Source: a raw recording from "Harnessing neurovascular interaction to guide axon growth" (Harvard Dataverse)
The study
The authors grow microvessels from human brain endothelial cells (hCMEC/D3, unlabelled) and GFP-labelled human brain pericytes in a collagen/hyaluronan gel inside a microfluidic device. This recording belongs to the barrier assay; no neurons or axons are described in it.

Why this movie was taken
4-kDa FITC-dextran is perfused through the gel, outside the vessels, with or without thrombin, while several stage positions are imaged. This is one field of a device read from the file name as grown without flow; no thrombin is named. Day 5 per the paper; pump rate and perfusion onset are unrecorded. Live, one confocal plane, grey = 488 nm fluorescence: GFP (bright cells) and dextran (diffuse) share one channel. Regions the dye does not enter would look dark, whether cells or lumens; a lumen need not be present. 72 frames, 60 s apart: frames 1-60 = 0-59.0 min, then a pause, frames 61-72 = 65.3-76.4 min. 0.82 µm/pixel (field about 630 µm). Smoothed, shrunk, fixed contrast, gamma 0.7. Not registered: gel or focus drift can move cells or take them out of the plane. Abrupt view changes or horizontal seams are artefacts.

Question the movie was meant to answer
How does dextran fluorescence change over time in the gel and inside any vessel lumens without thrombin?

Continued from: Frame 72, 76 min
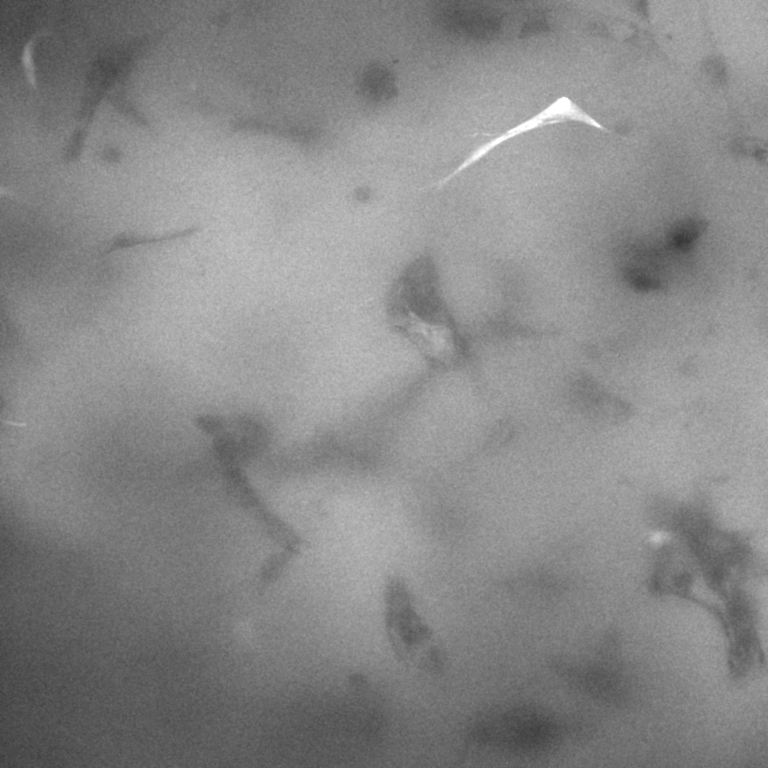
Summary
In this human brain endothelial–pericyte culture, 4-kDa dextran spreads through hydrated gel, while cell bodies or sealed vessel walls should delay its entry. At 0 min the gel held little detectable dye, and sparse GFP-positive pericytes stood out. By 5 min the matrix was brightening and excluded zones appeared: a branched band, a zone beside the star-shaped pericyte and a right-hand cluster. Dye arrived first at the lower left, which reached half of its pre-pause level in about 6 min, and last at the upper right, which took about 18 min. The lower-left corner stayed dim although it loaded first, so its dimness has a fixed cause.

The excluded zones brightened with the gel. By about 20 min they settled at a constant fraction of it: about 77% for the branched band, 71% for its link, 66% for the cluster and central zone, and 50% for the two-lobed body. These fractions then moved by only one or two percentage points to 76 min. Mottled, branching shapes suggest cells or cell cords more than open lumens. The large pericyte stayed bent and spread, but its lower arm and fine ends faded, so small shortening cannot be separated from rising background and focus drift.

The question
The movie answers this partly. For the gel, the answer is clear. By the recording's own timing, dextran fluorescence reached about 55% of its final rise at 15 min, 83% at 33 min, 88% at 42 min and 96% at 59 min. It stepped up about 5% across the pause and was then level within about 1% from 65 to 76 min. There was thus no plateau before the pause. Bleaching while imaging, with recovery during the pause, could contribute to the step.

For lumens, the movie gives no firm answer, because none can be identified. Contrast held so closely that less than about a tenth of the excluded signal can have filled after 24 min. A 20-µm lumen would need a permeability of roughly 10⁻⁸ cm/s to do this. In another hCMEC/D3 microfluidic model, 10-kDa dextran crossed at 15 × 10⁻⁶ cm/s [PMC6584314], so solid cells under out-of-plane dye are the likelier explanation. Dark zones also persist for an hour in a thrombin-treated field from a different gel, so darkness alone does not report a tight barrier. That field is not a matched control. The frame labels run up to four minutes late before the pause.

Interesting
1. The small pericyte right of centre is bright at 0 min, keeps about a quarter of its signal above the gel at 42 min, and is a faint shadow from 59 min. The cell may remain, excluding dextran while its GFP bleaches or leaves focus. A GFP spot beside the right-hand cluster does not fade, so uniform bleaching cannot explain everything. Some "unlabelled" shadows could therefore be pericytes. Confidence is moderate; separate dye colours and endothelial and pericyte stains would test it.

2. The pocket beside the central dark cell lies where the star-shaped pericyte's body was at the start. Its excess over the gel falls until about 33 min, then rises slightly as streaks sharpen, to about 5% above the gel expected there at 74 min. Residual pericyte GFP returning toward focus is most likely; dextran uptake or binding is possible. Confidence is moderate; a red dextran with z-stacks, then washout, would separate these.

3. Cells shift by 2–10 µm between 5 and 76 min in a graded pattern: most at the upper left, least around the large pericyte, with the lower cells also moving downward. This amounts to about 1% stretch in both directions, and another field of the same device also spreads sideways. Gel swelling or perfusion pressure fits better than independent migration; a focus-related change in magnification could contribute. Confidence is moderate. Embedded beads, tracked with and without perfusion and with myosin inhibition, would tell.

